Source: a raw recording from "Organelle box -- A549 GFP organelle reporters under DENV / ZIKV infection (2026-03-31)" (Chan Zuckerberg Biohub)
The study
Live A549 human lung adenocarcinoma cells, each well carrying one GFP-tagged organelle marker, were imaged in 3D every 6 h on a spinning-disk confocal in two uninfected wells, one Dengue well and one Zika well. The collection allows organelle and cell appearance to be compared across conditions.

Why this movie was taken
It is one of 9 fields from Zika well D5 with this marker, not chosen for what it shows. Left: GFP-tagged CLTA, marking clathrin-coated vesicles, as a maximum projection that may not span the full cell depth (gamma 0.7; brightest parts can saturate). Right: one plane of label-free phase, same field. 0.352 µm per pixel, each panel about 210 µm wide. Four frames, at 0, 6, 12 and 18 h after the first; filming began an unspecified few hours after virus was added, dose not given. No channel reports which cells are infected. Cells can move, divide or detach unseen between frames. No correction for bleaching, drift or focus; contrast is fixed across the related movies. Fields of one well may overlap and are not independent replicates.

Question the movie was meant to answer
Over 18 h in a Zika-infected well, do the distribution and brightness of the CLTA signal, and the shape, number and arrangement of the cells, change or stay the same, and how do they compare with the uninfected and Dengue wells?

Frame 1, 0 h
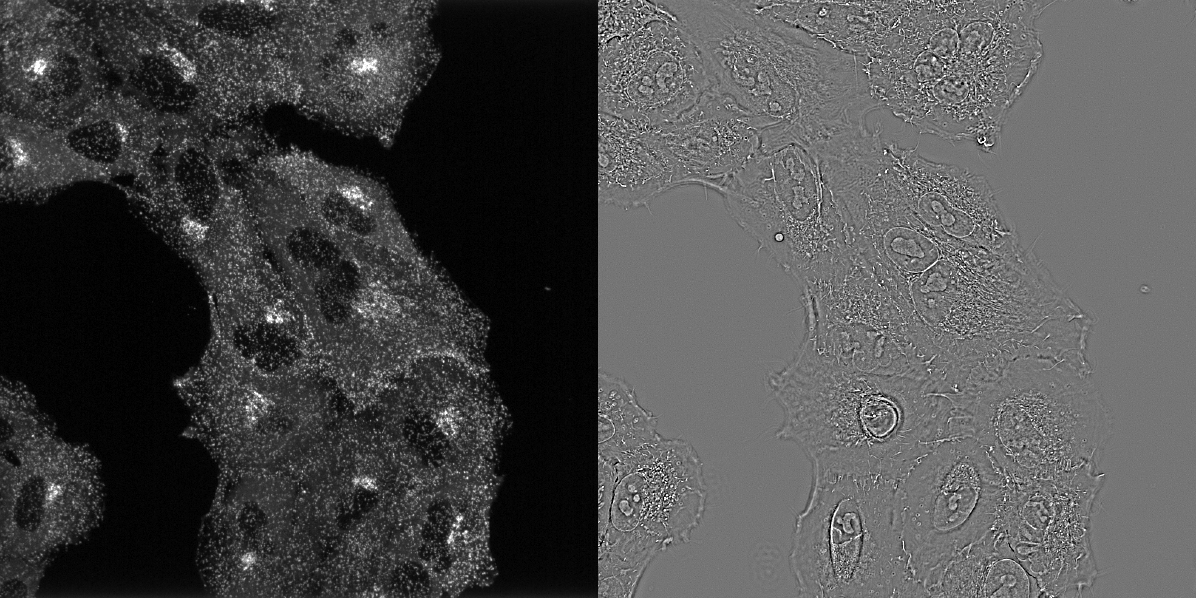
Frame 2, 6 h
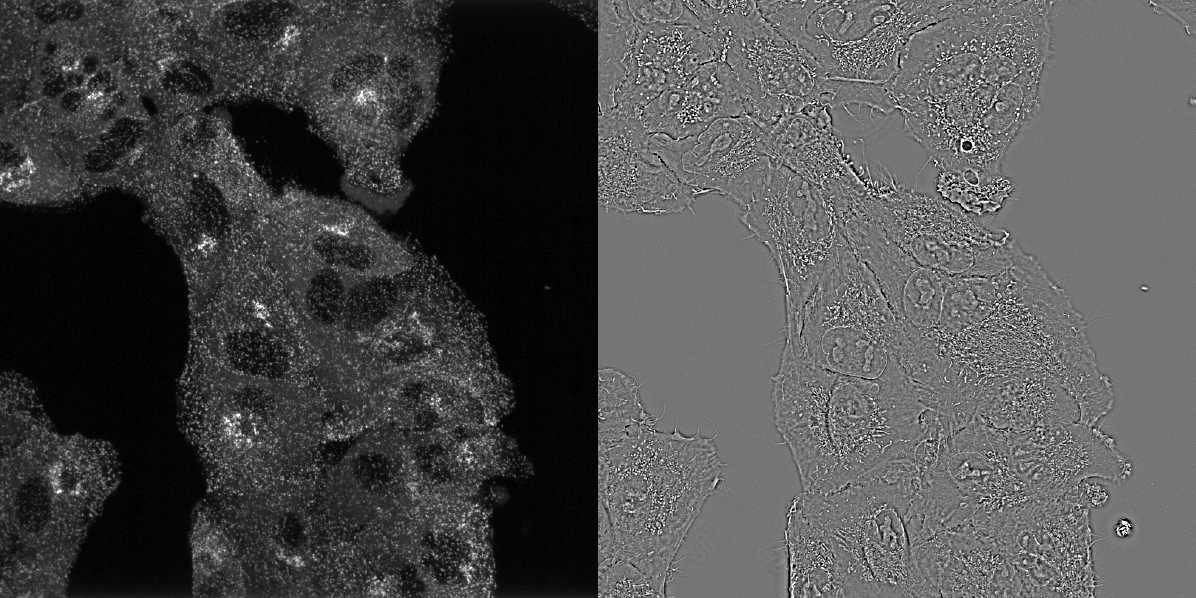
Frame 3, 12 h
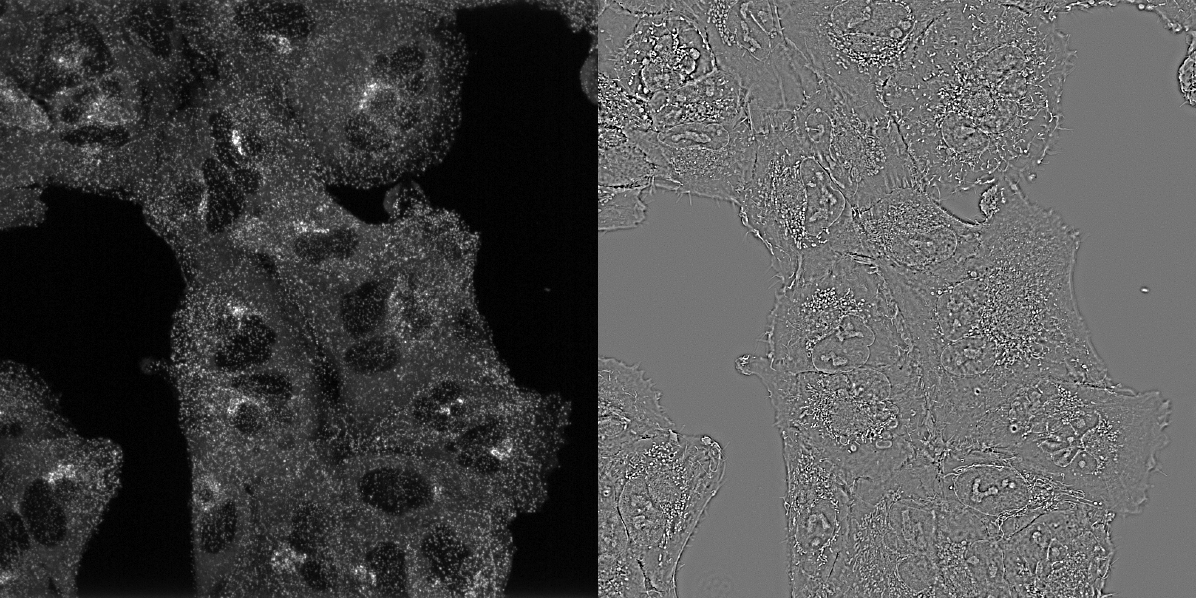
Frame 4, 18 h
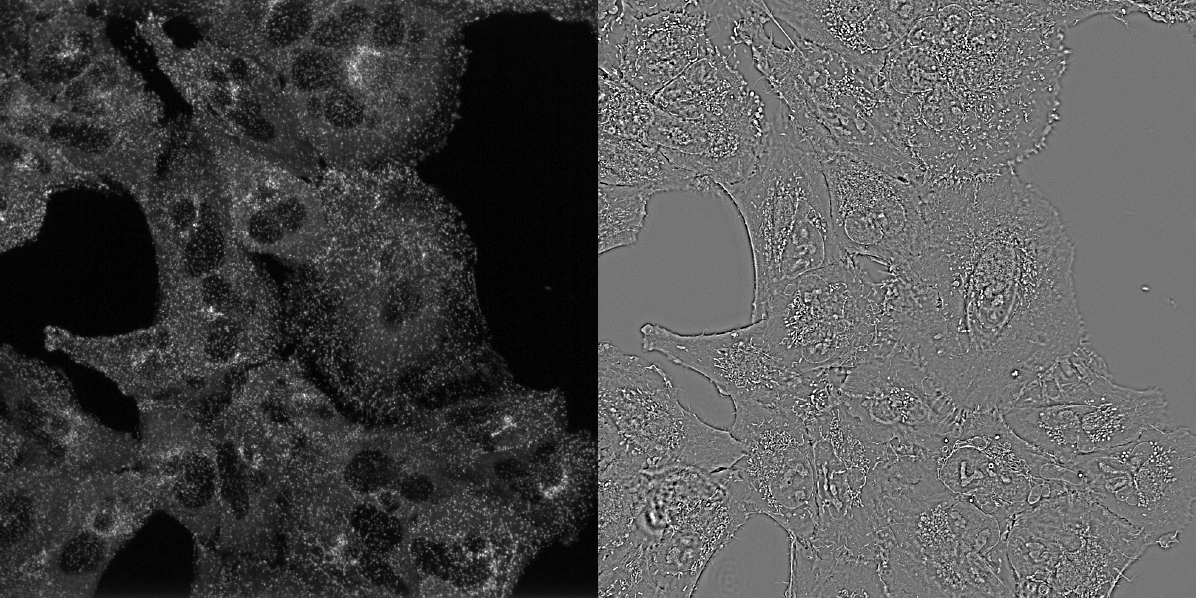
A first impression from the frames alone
Perinuclear clathrin compartment loosens while scattered coats persist. Frames: compact, bright juxtanuclear CLTA clusters at 0 h become weak, open or fragmented by 18 h, while scattered puncta remain abundant. The earlier measurements give typical cluster contrast over cytoplasm of 3.7, 3.0, 2.9 and 2.5. Uninfected fields end at 3.2 to 3.5, while another Zika field and a Dengue field end near 2.5. Inference: the change is selective for the trans-Golgi/recycling pool, and flavivirus remodelling is plausible. A well difference, flattening or a focus shift is not excluded.

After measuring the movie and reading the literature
Clathrin's central cluster fades in virus wells
Over 18 hours the bright knot of clathrin beside the nucleus faded more in all three fields opened from one Zika and one Dengue well than in three fields from two uninfected wells, and by eye it looked looser, while clathrin dots elsewhere declined about equally in every well.

GFP-CLTA in A549 cells marks scattered coats and a knot beside the nucleus, usually clathrin on trans-Golgi and recycling membranes (established knowledge; no second marker here). The claim was that in this Zika field the knot loosens over 18 h while the scattered coats persist.

The claim needs tests that these movies cannot give: viral antigen per cell, replicate virus wells, a TGN marker and full-depth stacks. One test that could be run went against part of it. Dimming the 0 h knots without changing their shape reproduces the apparent widening, and two other shape measures show no consistent spread. Loosening therefore rests on the eye: in a shuffled gallery 28 of 34 virus-well knots at 18 h were open, dispersed or weak, against 6 of 36 uninfected. Weakness was part of that category.

The fading itself is firm. Contrast of the twelve strongest knots falls 41% in the main field, 39% in a second Zika field and 35% in a Dengue field, against 14%, 27% and 8% in three uninfected fields. All start alike, and 3/3 virus-well fields end below 3/3 uninfected ones. Three against three fields cannot go below p = 0.1, and one uninfected field is intermediate. Some fading therefore belongs to time in culture.

The scattered puncta also dim, by 18-19% in the virus wells and 20-29% in the uninfected wells, so nothing there is specific to virus. Losses well below 30% would have been missed.

Lateral focus, saturation and bleaching do not explain the difference. The maximum projection might: if cells thickened and the stack were truncated, knots could leave it. Crowding is unlikely as the main cause, because the fullest uninfected field kept 12/12 compact knots.

The best explanation, at about 65%, is disturbance of the Golgi/TGN by infection, as the viral compartment grows beside the nucleus. A few cells in the second Zika field show CLTA rings round dark juxtanuclear zones, with organelles ringing them in phase; these are uncounted examples. Cause and mechanism are inferred, and a well effect remains the chief rival.

The record has no paper. The nearest known result is Golgi dispersal around the Zika viroplasm (PMC8699624); GM130 dispersal is reported for both viruses (PMC8648732). My limited search found no report of the clathrin pool itself fading live in A549 under both viruses. It is a new case of a known kind. The decisive test is TGN46, AP-1 and viral antigen staining in replicate wells: antigen-negative cells in the same well should keep their knots.

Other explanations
1. Well or handling difference unrelated to virus: about 18%. For: one well per virus. Against: two virus wells agree, two uninfected wells fade less, all start alike. Only replicate wells or antigen staining would settle it.
2. Time in culture, crowding or flattening as the main cause: about 8%; it surely contributes, since uninfected contrast falls 8-27%. Against: U1_7 covers the most area at 18 h (0.86) and has 12/12 compact clusters.
3. Focus or maximum projection: about 6%. Lateral blur is excluded by sharpness and the blur test. If cells in the virus wells thickened, clusters could rise above a truncated stack and fade; the movies cannot test this.
4. Bleaching or saturation: about 1%; overall signal falls alike and saturation works the other way.
5. Remainder, other causes: about 2%.
Within the main explanation, general stress, interferon or cell-death responses cannot be told from the viral compartment itself.

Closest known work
Nearest: PMC8699624 (opened passages). Zika in SNB19 cells, 24 h: GM130 Golgi goes from one contiguous unit to a dispersed structure on the surface and/or core of a toroidal viroplasm, in 100% of cells with mature viroplasms. Differs: fixed astrocytoma cells, GM130, Zika only; no clathrin hit in the find.
PMC13517270 (opened passages): same reorganisation, partly reproduced by NS3 alone; no clathrin or TGN hit.
PMC8648732 (opened passages): DENV and ZIKV both disperse GM130 at 48 h in Vero, BHK-21 and C6/36. Same: both viruses. Differs: cis-Golgi, later, other cells.
PMC4474434 (opened passages): AP-1A partly colocalises with dsRNA near the nucleus in DENV-infected Huh7; a possible link to clathrin, which the passages read do not show imaged.
PMC13288479 (opened passages): Zika replication vesicles cluster at the MTOC in A549.
PMC8435300 (abstract only): Golgi barely visible by EM in Zika-infected glioblastoma cells.
Left as new: fading of the central CLTA pool, live, in A549, in wells of both viruses, without extra loss of scattered puncta.

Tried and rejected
Radius of gyration and largest piece: withdrawn as evidence of loosening after the dimming control reproduced the wider radius. Area above 2.2x cytoplasm: no difference at 18 h (36 vs 39 µm2, p 0.15). Piece count: weak, 2 vs 1, and likely contrast-dependent. Core-concentration index and mid/inner ratio: no consistent change. At 12 h the first detector's core ratio in the main field rose (4.32 to 5.06) before falling to 4.02; that detector also picked edges and puncta and was replaced. Ring detector: unspecific, fired on nuclei and gaps. Cells could not be tracked reliably at 6 h spacing.

